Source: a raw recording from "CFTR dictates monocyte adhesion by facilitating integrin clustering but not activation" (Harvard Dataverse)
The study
The authors ask how the chloride channel CFTR, mutated in cystic fibrosis, affects monocyte adhesion and integrins. Flow-chamber recordings were collected on three days, with or without the chemokine CCL2 and with 0, 10 or 50 µM CFTR inhibitor, to compare cell behaviour under flow.

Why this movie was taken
It is one of several fields with CCL2 and no inhibitor. 'Adherence' names the assay, not each cell's behaviour. Monocyte source is not recorded here (other folders use human blood monocytes). The paper describes a P-selectin and ICAM-1 coating; the sheets label the run '5P10I10CCL2'. No addition during the movie is recorded. Single panel, transmitted light with DIC-like relief; nothing is fluorescent and integrins are not labelled. Dark bands at top or bottom appear to be channel walls. Flow is right to left (inferred from motion); shear stress and time since perfusion began are unknown. 512 x 512 px, about 0.97 µm per pixel (inferred); 30 raw frames, 0.1 s apart (inferred), 0 to 2.9 s. Fixed contrast, no registration. The short duration limits judging lasting attachment; cell density differs between fields.

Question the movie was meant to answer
How do individual monocytes behave on the coated surface under flow with CCL2 and no CFTR inhibitor?

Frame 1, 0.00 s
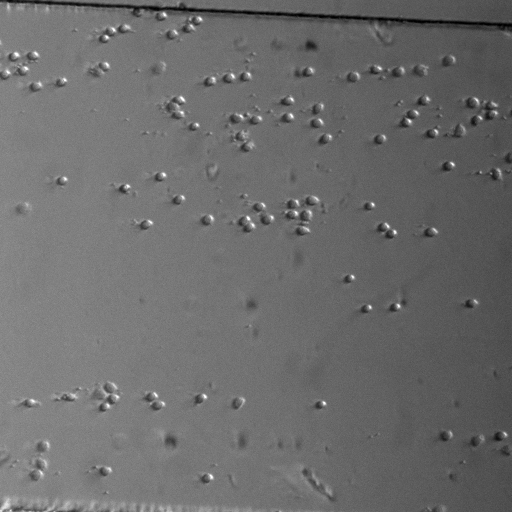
Monocytes leave the blood by a sequence this chamber imitates. P-selectin binds PSGL-1 on the cell with fast-on, fast-off bonds that hold a passing monocyte briefly and let it roll. CCL2, acting through CCR2, then signals inside the cell to switch the integrins LFA-1 and Mac-1 (and VLA-4, whose ligand VCAM-1 is not listed here) toward high affinity. LFA-1 and Mac-1 can then grip ICAM-1 and resist the drag of flow. The wider study asks whether CFTR supports that integrin step; with CCL2 present and CFTR uninhibited, this field shows how cells behave when the pathway is intact.

Several dozen monocytes, roughly 12 µm across, already lie in focus at the coated surface, so capture probably began before recording. Most are round and compact, with little sign of spreading; a few are elongated or irregular. Many sit in pairs, clusters or short rows, which could reflect captured cells slowing or catching others, or patchy coating. Small particles near some cells may be platelets or fragments, but nothing identifies them.

A single frame cannot separate rolling from firm arrest, and integrin state is not visible. Displacement along the right-to-left flow over the next seconds will be the test.

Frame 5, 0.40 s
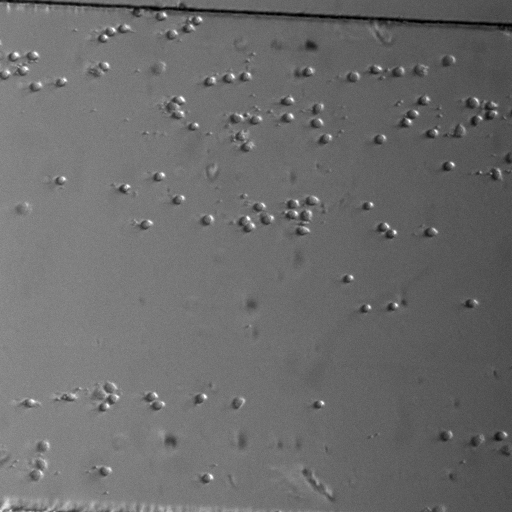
The monocytes now separate into two behaviours. Most hold their positions against the flow, including nearly all those in clusters and the irregular or elongated cells. Roughly eight to ten, mostly compact, round and isolated, creep downstream by about 1 to 2 µm in 0.4 s, or some 3 to 5 µm/s. Examples are the scattered cells mid-channel and the lone cell below them.

Their displacement is small but builds in one direction while neighbours stay put, so the stage is not drifting. Cells carried freely near a wall would normally go much faster, so bonds are probably braking these movers. Slow rolling fits: PSGL-1 releases P-selectin at the trailing edge as new bonds form ahead, perhaps with partly activated integrins adding drag. Rotation is not resolved, so sliding remains possible.

The stationary cells are consistent with CCL2-triggered integrin grip on ICAM-1, but 0.4 s cannot exclude a pause or very slow rolling. I see no clear capture or detachment.

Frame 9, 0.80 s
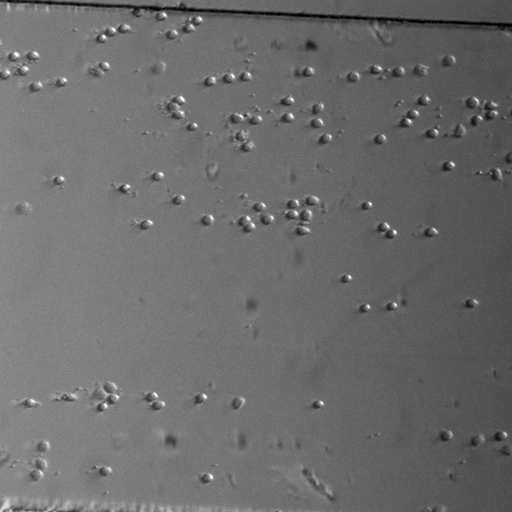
The same two groups persist. Ten monocytes move downstream at roughly 2 to 4 µm/s, covering about 1 to 2 µm in this interval. Two of them, at the edges of groups near opposite walls, are loosening their hold: each at least doubles its earlier displacement, and the one beside the lower cluster, which had shifted only about 0.3 µm, now draws 1.6 µm away from its stationary neighbours. Progress across two intervals favours repeated bond turnover, with PSGL-1–P-selectin bonds breaking and re-forming as they brake the cell, over a single slip. At this speed a 10 µm cell would need about 8 s per turn, so rolling still cannot be told from sliding.

Many movers look slightly smaller and rounder than the held cells. Smaller cells should feel less drag, so their motion probably reflects fewer or weaker bonds; they could be less activated monocytes or another leukocyte type.

The majority have now held for 0.8 s, strengthening the case for integrin-supported arrest on ICAM-1, although nothing here tests CFTR's role.

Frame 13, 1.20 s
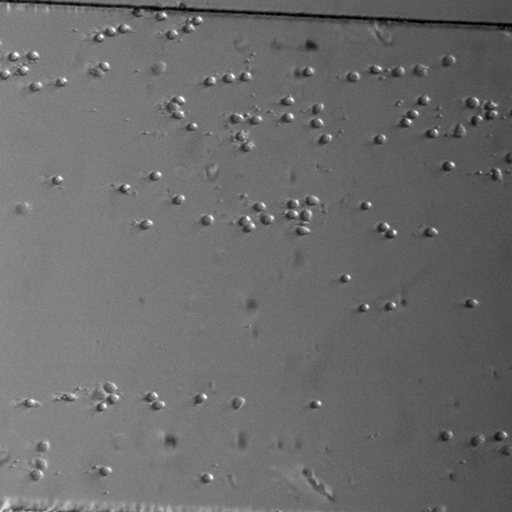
The moving monocytes keep slipping downstream under continuing bond turnover, and none arrests or breaks free. Their speeds now differ about fivefold. The isolated cell nearer the lower wall, the cell drawing away from its short row near the upper wall and one mid-channel cell each advance 2.1 to 2.4 µm, or 5 to 6 µm/s. Others cover 1 to 1.7 µm, and the slowest only about 0.5 µm. Held cells shift by less than about 0.2 µm over the whole 1.2 s, so this spread is real and suggests that the number of working bonds differs from cell to cell.

Some movers travel within 30 µm of monocytes that stay put, and two started almost touching them. Cells this close should meet similar flow, so the contrast probably lies in the cells, such as in PSGL-1 or integrin number or in how fully CCL2 has activated LFA-1 and Mac-1. Patchy ligand at that scale remains possible.

The small material beside one held cell lies on its downstream side, whereas a load-bearing membrane tether should extend upstream, so it is more likely attached fragments. The held majority has now resisted flow for 1.2 s, consistent with arrest.

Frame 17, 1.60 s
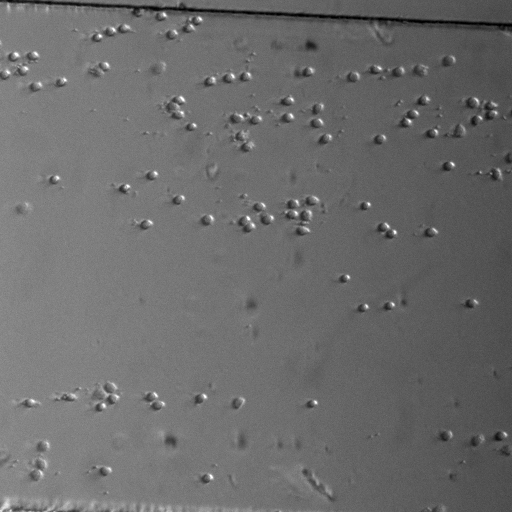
A few of the moving monocytes pick up speed, probably because fewer bonds hold them at once, while the rest keep creeping. The lone cell nearer the lower wall and one mid-channel cell each advance 3 to 4 µm, averaging 8 to 9 µm/s, and another mid-channel cell covers 2.6 µm. Their progress comes in bursts. The lone cell creeps for 0.2 s and then moves about 3 µm in the next 0.2 s, peaking near 17 µm/s before it is braked again; the faster mid-channel cell surges earlier, peaking near 13 µm/s. When neutrophils roll on P-selectin, the breaking of a single load-bearing tether produces a forward microjump (PMC4928115), so loss of one or a few bonds or tethers could cause these surges without release. No tether is resolved here. The slower movers cover only about 0.5 to 1.5 µm.

The faster mid-channel cell passes within about 30 µm of a monocyte that does not move, strengthening the case that adhesion differs between cells. The isolated cell farther downstream leaves a small particle behind it fixed in place, so that particle is bound to the surface rather than carried along.

Most monocytes remain held after 1.6 s. No mover clearly arrests, so this interval shows no rolling-to-arrest switch.

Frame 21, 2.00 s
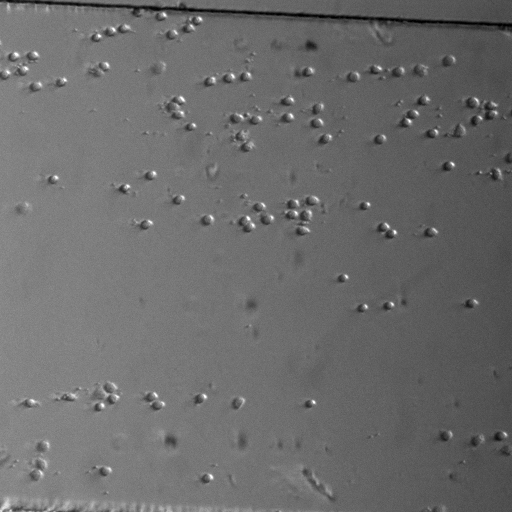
The monocytes that sped up have slowed again, which suggests that the number of bonds holding them rises and falls rather than failing outright. The lone cell nearer the lower wall advances 1.7 µm (about 4 µm/s), slowing through the interval. The faster mid-channel cell beside a held neighbour covers only 1.4 µm (3.5 µm/s), and the isolated cell farther downstream only 1.2 µm, all well below their previous pace. New P-selectin–PSGL-1 bonds, or some partly activated integrins, probably restored the braking; uneven ligand could contribute.

Meanwhile one of the three neighbouring mid-channel movers quickens from about 0.6 to 1.6 µm per interval, so the slowing is not shared by every cell and a general fall in flow is unlikely. The slowest movers cover about 0.4 to 0.8 µm, still clear motion beside the held cells. The slowing cells also still move, so this is not arrest, and a lasting CCL2-driven rise in integrin grip cannot be inferred from one interval.

Most monocytes, including those in clusters, remain held at 2 s, and I see no clear detachment or new capture.

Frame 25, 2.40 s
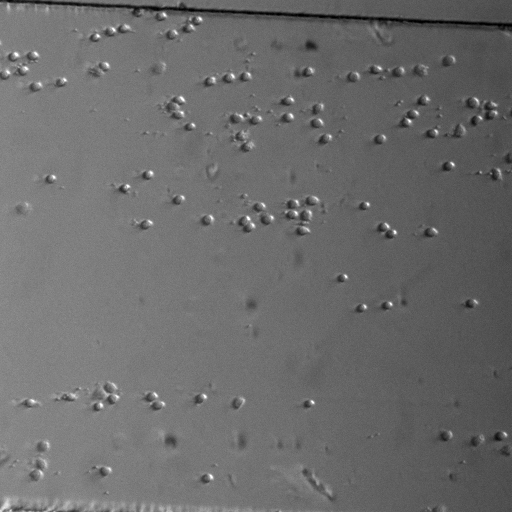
The moving monocytes are still braked, and their speeds keep shifting independently of each other, as expected if each cell hangs on a small, changing number of bonds. The mid-channel cell that had slowed beside a held neighbour speeds up again, advancing 3 µm (roughly 7 to 8 µm/s), spread over the interval. The neighbour, less than 30 µm away, does not move. The isolated cell farther downstream covers 2.5 µm, about half of it in a single 0.1 s step near 2.2 s (about 12 µm/s) between slower stretches, as if one or a few bonds gave way and others took the load. The lone cell nearer the lower wall slows further to about 1.2 µm.

A change in flow should affect these cells together, so their opposite changes point to local bond turnover, probably P-selectin–PSGL-1 bonds with variable help from integrins. The earlier slowing of the mid-channel cell was therefore temporary braking, not a step into stable CCL2-driven arrest. Other movers still creep about 0.5 to 1.6 µm. Most cells remain held at 2.4 s, with no clear capture, arrest or release.

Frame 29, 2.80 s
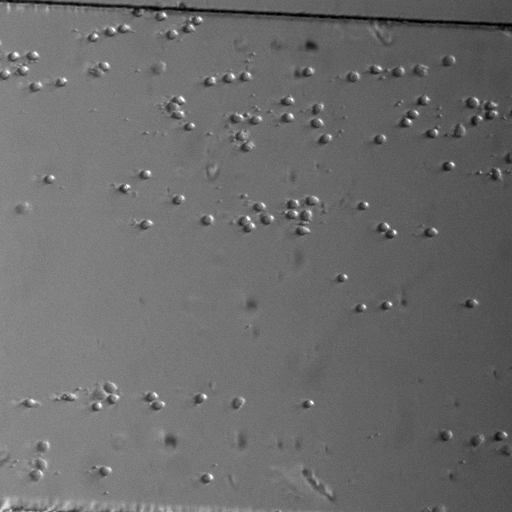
The moving monocytes are still held back by short-lived bonds, and one now comes close to stopping. A member of the mid-channel trio covers only about 0.3 µm in this interval, under 1 µm/s, and the trio's upstream cell slows to about 0.4 µm. More bonds, perhaps including integrins, probably hold them now; but slow creep continues, so arrest is not shown. The other movers carry on. The mid-channel cell beside the held neighbour advances 2.4 µm (about 6 µm/s), slightly slower than before, while the neighbour stays put. The isolated cell farther downstream eases to 1.4 µm, the lone cell nearer the lower wall covers about 0.8 µm, and the cell leaving its short row near the upper wall advances about 2 µm. The repeated slowing and quickening fits changing numbers of P-selectin–PSGL-1 bonds, probably with uneven integrin help.

Most monocytes, clustered or single, have now held for 2.8 s, and I see no capture, release or completed switch between states. With CCL2 and CFTR uninhibited, this field therefore shows mostly held cells alongside a slow-moving minority. Integrin-supported arrest on ICAM-1 is the likely explanation, but lasting adhesion needs longer recordings, and any contribution from CCL2 or CFTR needs comparison fields.

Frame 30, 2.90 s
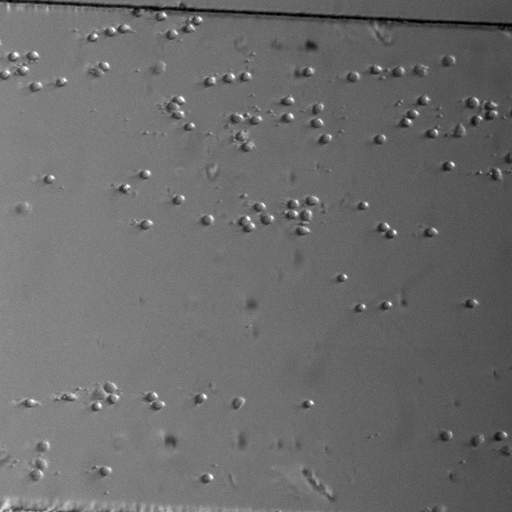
The two adhesion groups do not visibly change in this last 0.1 s. The held monocytes, including the pairs near the lower wall and the cluster there apart from the cell leaving its edge, keep their positions and outlines. All ten movers still shift downstream, by about 0.1 to 0.5 µm. Their average is near 2 µm/s, and the mid-channel cell that had almost stopped still creeps by about 0.1 µm. Individual steps vary this much in bursty motion, so one step cannot show a lasting change in braking. No cell is clearly captured, released or newly arrested.

Most monocytes have therefore resisted flow for the full 2.9 s, drifting no more than about 0.3 µm. Single selectin bonds usually last less than a second in other work, so many bonds must share the load, probably including LFA-1 or Mac-1 on ICAM-1. A large set of P-selectin–PSGL-1 bonds could also hold a cell this long; neutrophils can stay firmly adhered on P-selectin without added chemokine (PMC5291781). Stationarity alone therefore does not prove integrin activation. The movers probably form fewer or weaker attachments; whether CFTR contributes can be judged only against inhibitor-treated fields.

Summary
Monocytes brake on a vessel-like surface in steps. PSGL-1 forms short-lived bonds with P-selectin, then CCL2 can activate LFA-1 and Mac-1 to grip ICAM-1 more firmly. Both integrins are unlabelled, so only the mechanical result is visible. At 0.00 s roughly 80 cells already lay on the surface, so their capture was not recorded. By 0.40 s about ten cells were creeping downstream while the rest held still. The same ten kept creeping to 2.90 s. They covered about 4 to 15 µm each, averaging 1.5 to 5 µm/s, which is probably far slower than free cells near the wall. Their motion was jerky: brief bursts near 1.3 and 1.6 s reached 13 to 17 µm/s and another near 2.2 s about 12 µm/s, between stretches of slow creep, and one cell almost stopped after 2.3 s (under 1 µm/s). These uncoordinated changes suggest fluctuating numbers of bonds on each cell. Held cells stayed mostly round and drifted no more than about 0.3 µm, and I saw no capture, release or completed switch between states.

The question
With CCL2 and no CFTR inhibitor, nearly nine in ten monocytes in this field hold their positions under flow, while ten move slowly downstream. The movie answers the behavioural question partly. The 0.00 and 2.90 s frames show the two groups best, and those at 0.80, 1.60 and 2.40 s show that movement is progressive. Arrest is established only for 2.9 s. Rolling is likely for the movers, but rotation is unresolved, so sliding remains possible. Firm integrin adhesion is the probable explanation for the held cells, but many selectin bonds could also hold them. Same-day fields help: about 90% or more of cells also hold in two other CCL2 fields, whereas in two fields without CCL2 only about a third to under half hold and the rest creep at similar speeds. That supports CCL2 turning creeping cells into held ones, though shear and time since perfusion began are unknown. CFTR's part stays untested: in the one CCL2 field with inhibitor that I compared, essentially nothing moves, so flow there cannot be confirmed.

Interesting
First, many movers are smaller and rounder than the held cells, including three near one another in mid-channel; five of the eight movers that could be sized were smaller than every held cell that could be. They could be a less responsive subset: non-classical monocytes are smaller, and high CCR2 marks the classical subset (PMC6676221). Lymphocyte contamination is another possibility, or held cells may look wider because they flatten on the surface. Confidence in the size difference is moderate, and in identity low. Staining CD14, CD16, CCR2 and CD3 while tracking would test it.

Second, movers change speed in independent bursts, even beside stationary cells. Each may hang on few bonds; in rolling neutrophils, one breaking tether causes a forward microjump (PMC4928115). Uneven ligand is also possible. Confidence in the fluctuations is high, and in their cause low. Faster imaging, labelled membrane and ligand, and PSGL-1 or integrin blockade would separate these.

Third, small fixed particles lie beside several held cells, and one stayed in place as a mover left it. They could be platelets, which might support adhesion, or cell fragments. Confidence in fixation is fairly high, and in identity low. CD41 and membrane labelling, plus platelet depletion, would test this.

